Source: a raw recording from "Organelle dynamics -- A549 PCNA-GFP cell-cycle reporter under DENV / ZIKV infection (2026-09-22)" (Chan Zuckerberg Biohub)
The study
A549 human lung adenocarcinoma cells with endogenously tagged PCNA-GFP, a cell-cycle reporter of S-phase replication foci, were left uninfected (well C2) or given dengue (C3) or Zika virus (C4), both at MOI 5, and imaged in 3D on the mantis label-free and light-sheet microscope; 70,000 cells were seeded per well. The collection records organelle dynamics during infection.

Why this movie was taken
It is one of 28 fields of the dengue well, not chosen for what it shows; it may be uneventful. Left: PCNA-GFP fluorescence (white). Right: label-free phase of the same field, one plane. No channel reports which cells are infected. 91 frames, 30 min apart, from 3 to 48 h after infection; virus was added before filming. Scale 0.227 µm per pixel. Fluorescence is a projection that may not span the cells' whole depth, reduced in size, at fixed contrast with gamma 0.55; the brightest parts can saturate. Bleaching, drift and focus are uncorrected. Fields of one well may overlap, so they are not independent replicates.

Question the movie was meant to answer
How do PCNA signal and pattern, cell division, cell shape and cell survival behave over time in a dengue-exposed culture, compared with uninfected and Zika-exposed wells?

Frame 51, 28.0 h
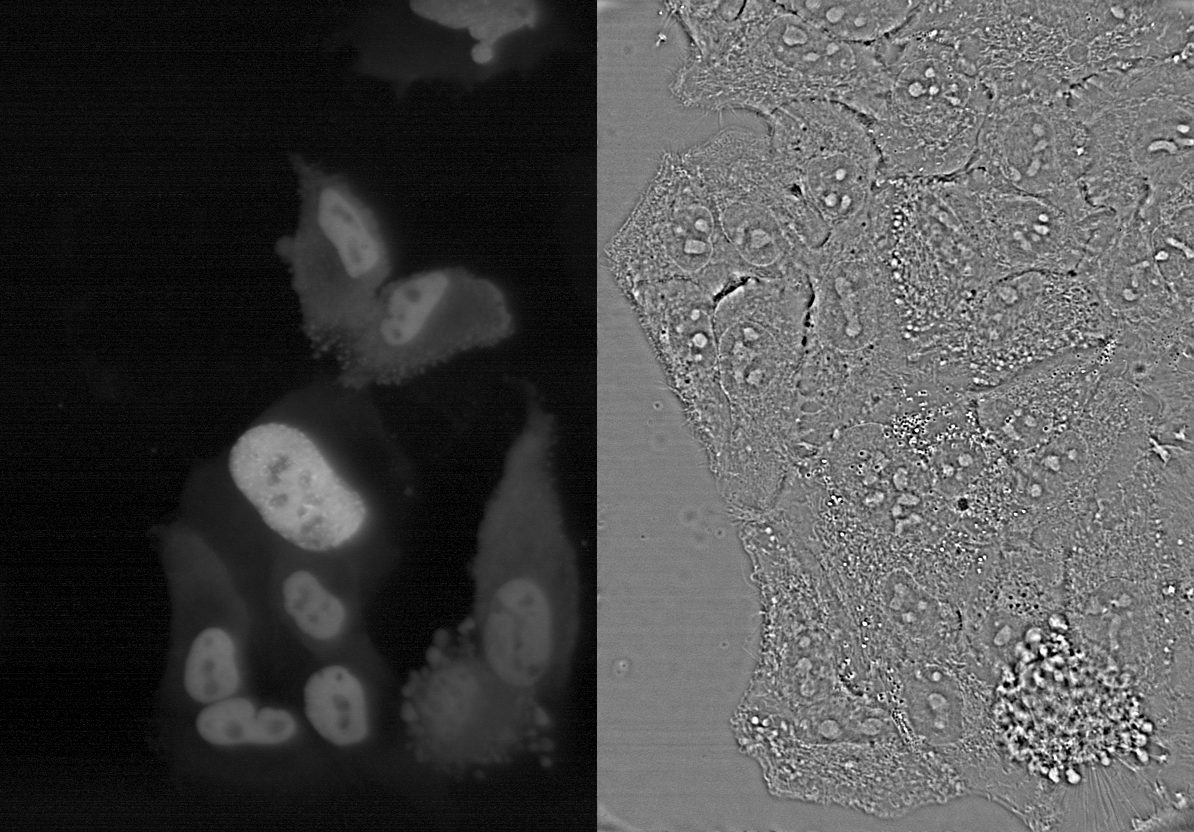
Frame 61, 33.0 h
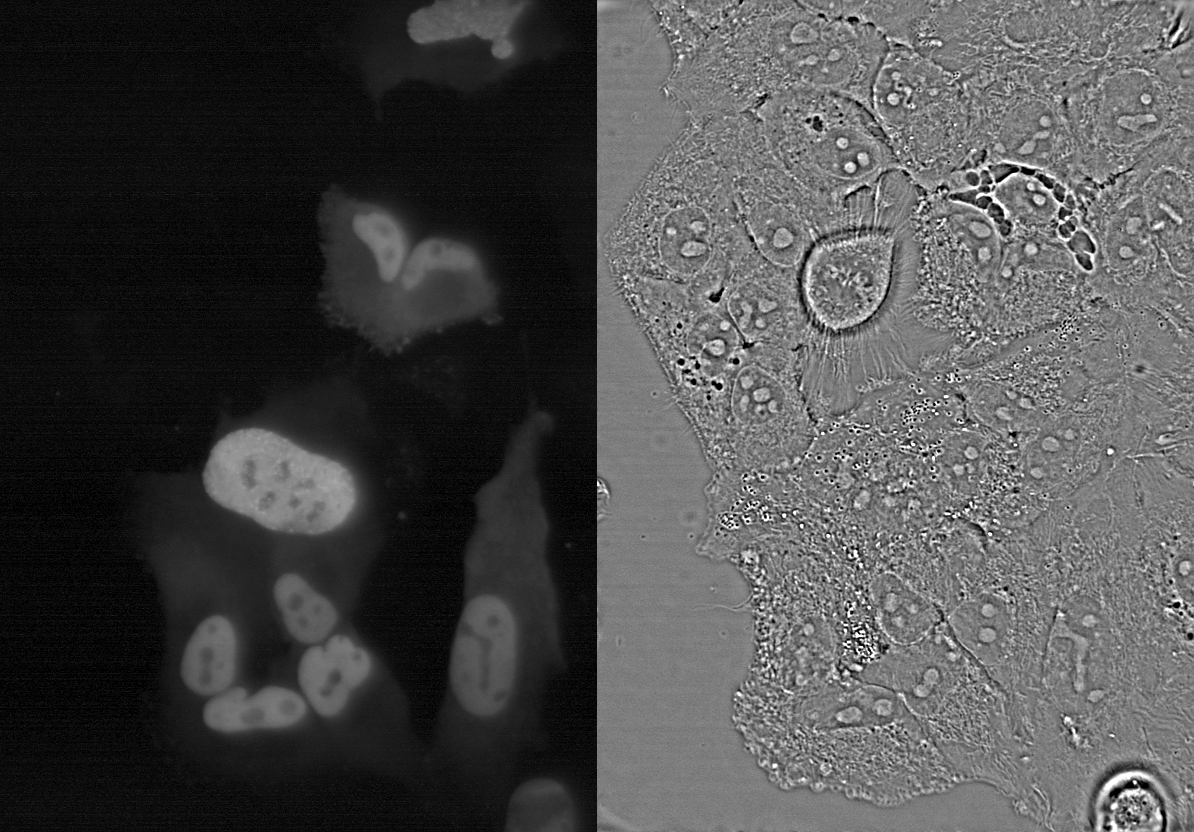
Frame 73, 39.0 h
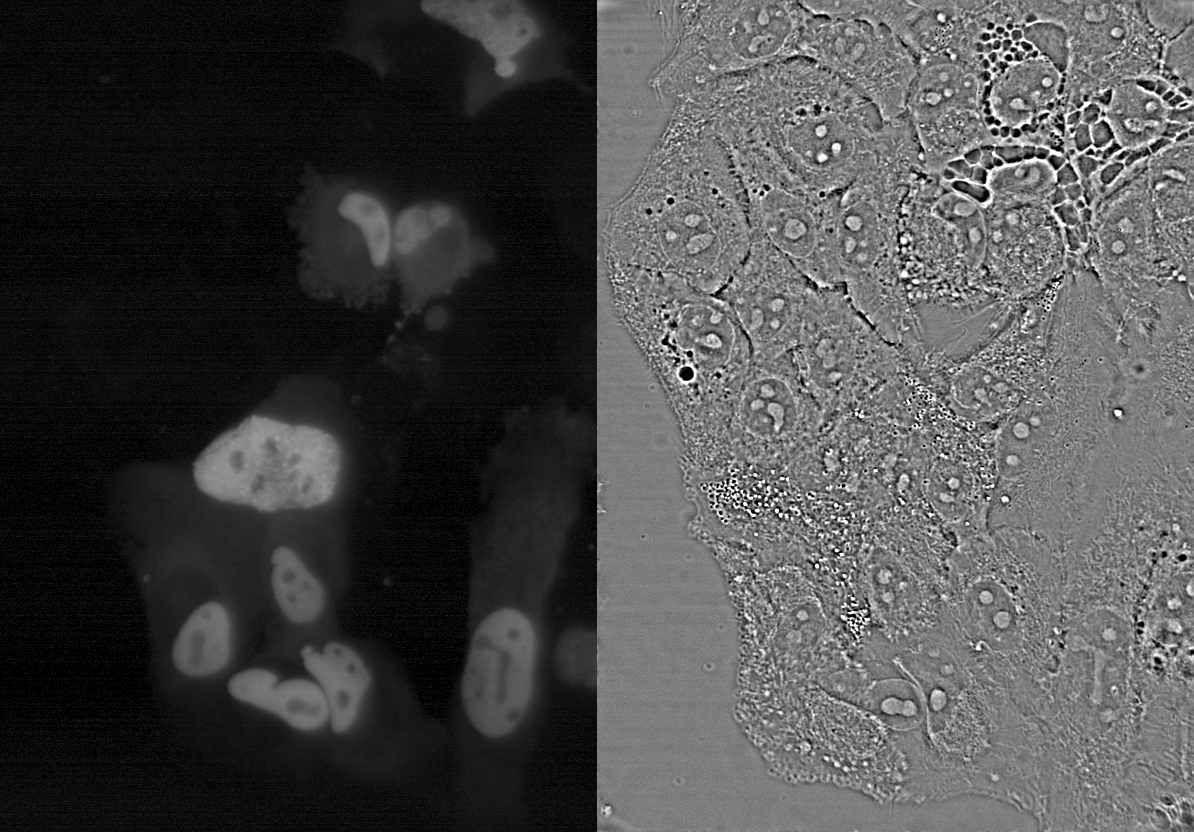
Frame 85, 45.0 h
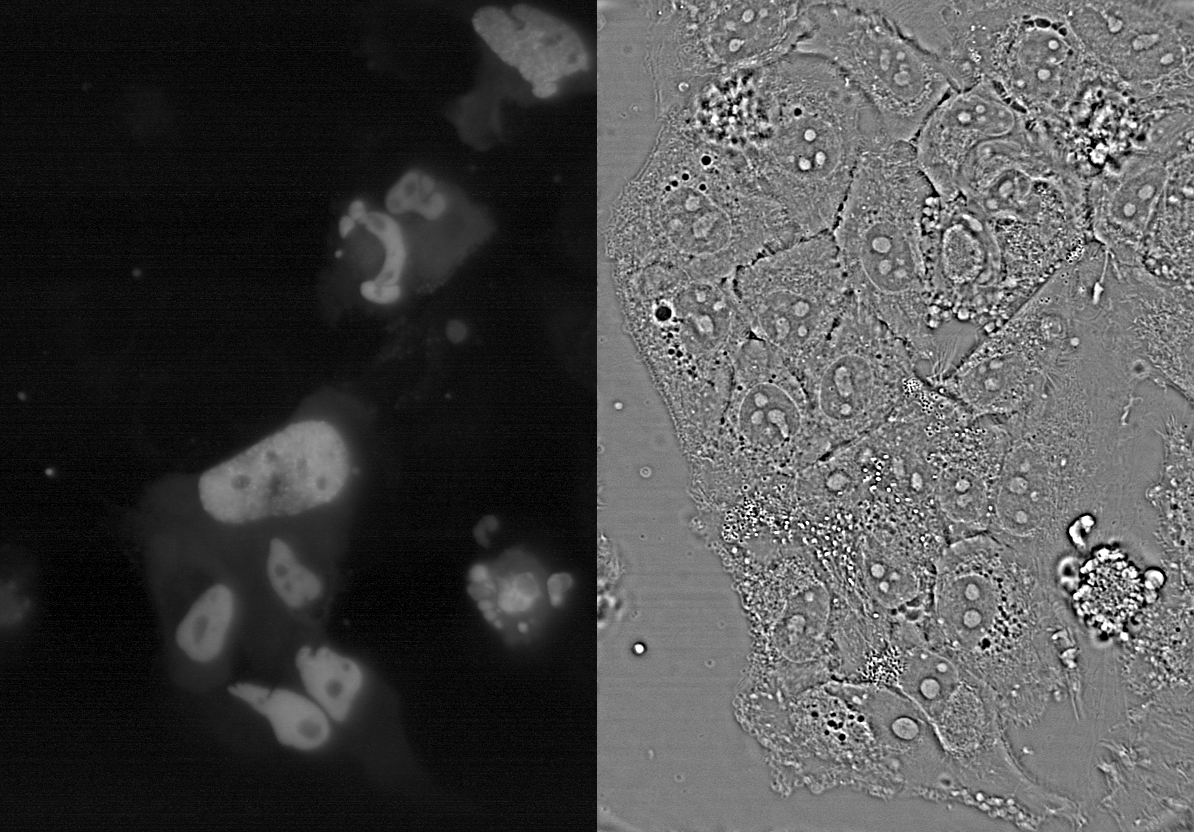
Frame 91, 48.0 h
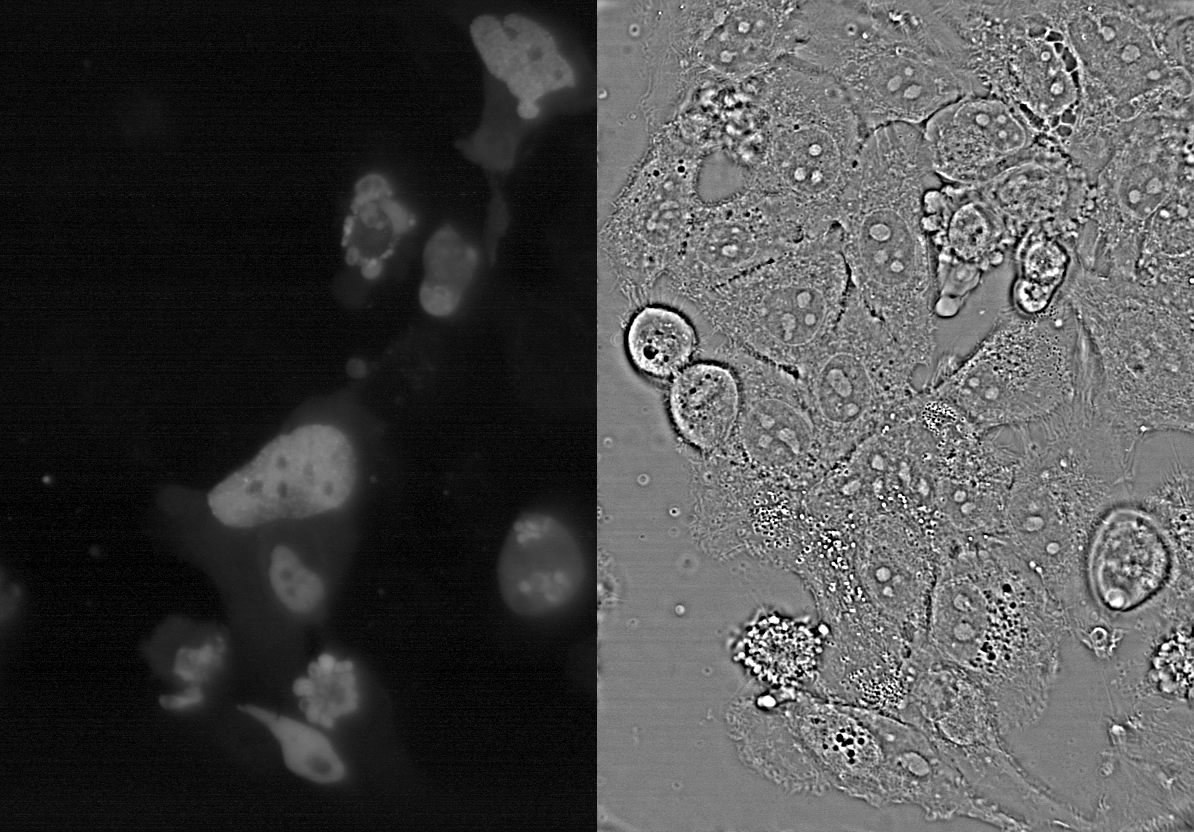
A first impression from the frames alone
Crescent nucleus around a PCNA-negative oval: possible engulfment of an untagged cell by a tagged one. Seen: from about 30 h the upper daughters' nuclei become pressed and bent. By 42.5-45 h one is a crescent, then almost a ring, around a rounded PCNA-poor compartment. Phase shows an oval with its own outline inside the granular cell, and a PCNA-poor oval seems to remain as the tagged cell contracts at 46.5-48 h. Earlier notes place an untagged nucleus inside a vacuole-lined arc at this border from 30.5 h. Established: a crescent host nucleus pushed aside by a round inner body is typical of entosis and other cell-in-cell events. In other work flaviviruses also build juxtanuclear membrane compartments that indent nuclei into kidney shapes. Inference: the compartment could be a live or dying untagged cell, a large vacuole, or a viral replication compartment. The first would be an unreported fate in this culture and could contribute to the host's death.

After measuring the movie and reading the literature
Crescent nucleus probably wraps a viral compartment
In dengue-exposed lung cells some nuclei bend around a large granular body that seems to gather inside the cell itself, which fits the already described dengue and Zika replication compartment better than a swallowed neighbouring cell, although nothing here labels virus or membranes.

What cannot be settled comes first: no label shows virus, ER or membranes, the z-stack is not available, and there is one well per condition. Identity and cause are therefore inference.

The shape is real in one cell. The left upper daughter's nucleus bends from about 36 h, is a crescent by 40-43 h and nearly surrounds an oval by 45-46 h. The oval has a sharp outline, coarse granules and no nucleoli in phase. Its sister makes a similar body under an arched nucleus but never a near-ring.

Two parts of the original description fail. The oval is not PCNA-negative: it is dim only beside the nucleus. At matched distance from the crescent it was brighter than the other side in two of three tests; in the third the sister's cytoplasm was as bright. And the untagged nucleus named as the inner cell remains a separate neighbour to about 42 h.

Engulfment fits poorly. None of three bodies followed shows an entering cell. The clearest, in dengue field 0090, begins as a rounded nucleus with no body, flattens at 25-27 h as granules gather in place, and is a crescent by 37-40 h. At 42.5 h I count by eye, not blind, 9 clear bodies in four infected fields (3, 3, 1 dengue; 2 Zika), none clear at 12.5 h in the same fields, and none clear in two uninfected fields. One uninfected cell is a partial look-alike, with lobed post-mitotic nuclei in an arc beside a PCNA-poor area, and another uninfected nucleus arches over a neighbour. Curvature alone is thus not specific, and automatic shape scores were too unreliable to use.

The best account, about 82% likely, is the replication compartment of flaviviruses, host ER condensed beside the nucleus. PMC8699624 describes it with a concave, bean-like nucleus in Zika and a similar compartment in dengue, mature at 48 h. PMC10754076 gives a size of 50-300 µm2; two bodies here are 124 and 146 µm2. No hollow core was seen here, unlike the toroids in those cells.

Projection could add out-of-plane GFP to the oval and hide its depth, but not create the gradual change in both channels. What is left as new is small: one nucleus that became a near-ring with pieces at its tips before death. Whether the body causes that, or how often it happens, is untested. The 3D stack plus ER, NS3 or dsRNA staining would settle it; a membrane-bounded nucleus inside the oval would overturn this reading.

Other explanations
1. Entosis/cell-in-cell (first reader), about 0.05. For: crescent host nucleus round an outlined body. Against: no entry in 3 of 3 bodies followed (two sisters f48-79; one in 0090 f30-62), no nucleoli in the oval, the named neighbour nucleus stays outside, similar bodies in 9 cells of infected fields only, GFP in the oval area above blur in 2 of 3 tests. A dim tagged inner cell is not excluded by the GFP test.
2. ER/Golgi/centrosomal gathering from stress, not a replication site, about 0.09. For: no viral label; both sisters die soon after. Against: bodies appear 10 h or more before death; none clear in dying cells of uninfected fields at the frames viewed.
3. Overlying or underlying cell, or nuclear sheet projected over the oval, about 0.03. Against: oval stays locked in the concavity as the host moves and rounds. Needs the z-stack.
4. Empty vacuole, about 0.01. Against: granular content unlike the smooth vacuoles beside it.
5. Imaging artefact: the fluorescence projection and single phase plane could hide whether the oval is inside, above or below, and could add out-of-plane GFP to it. They could not produce the gradual crescent and matching phase outline over many frames. Frames were not averaged; excerpting is covered by viewing f48-79 in full.

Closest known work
Nearest: PMC8699624 (opened at matching passages). SNB19 cells: Zika condenses ER into a viroplasm beside the nucleus (79% of infected cells at 24 h), 'the nucleus is typically distorted into a concave bean-like shape', and dengue serotype 2 forms similar viroplasms, mature at 48 h (its Fig. 1f,g by text; not seen). Same: dengue, late timing, juxtanuclear body, concave nucleus. Differs: labelled cells, another cell line, toroid with a hollow core (not seen here); near-ring nucleus not mentioned in the passages read.
PMC10754076 (opened): ER clusters converge live into perinuclear compartments of 50-300 µm2 in Zika; dengue likewise by text. Same: size, in-place growth.
PMC13517270 (opened): Zika NS3 alone forms a spherical juxtanuclear compartment; discrete toroids consistent only in one Zika strain of those compared.
PMC9640912 (opened): perinuclear ER signal rises in live dengue-infected cells.
PMC10766649 (opened): Zika gathers ER and cytoskeleton near the nucleus.
PMC3447744 (opened): cytomegalovirus kidney-shaped nucleus wraps its assembly compartment.
Search for entosis with flaviviruses: nothing relevant.

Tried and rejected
Nuclear solidity by local threshold failed: it merged dim nuclei with cytoplasm and scored uninfected fields equally badly. A gradient version caught visible crescents (0.71-0.88); fractions below 0.92 late were 0.38, 0.38, 0.45 (dengue), 0.44 (Zika), 0.11, 0.11 (uninfected). Against: uninfected fields gave 0.35 and 0.29 in mid-movie, early dengue fields 0.12-0.24, nuclei merged, S-phase nuclei were mis-cut, and cells recur across frames. Not used as evidence. Single-nucleus tracking jumped between touching nuclei and is discarded; only hand-set sizes are kept. The blur test was indecisive in 1 of 3. The f80 count is by eye and not blind.

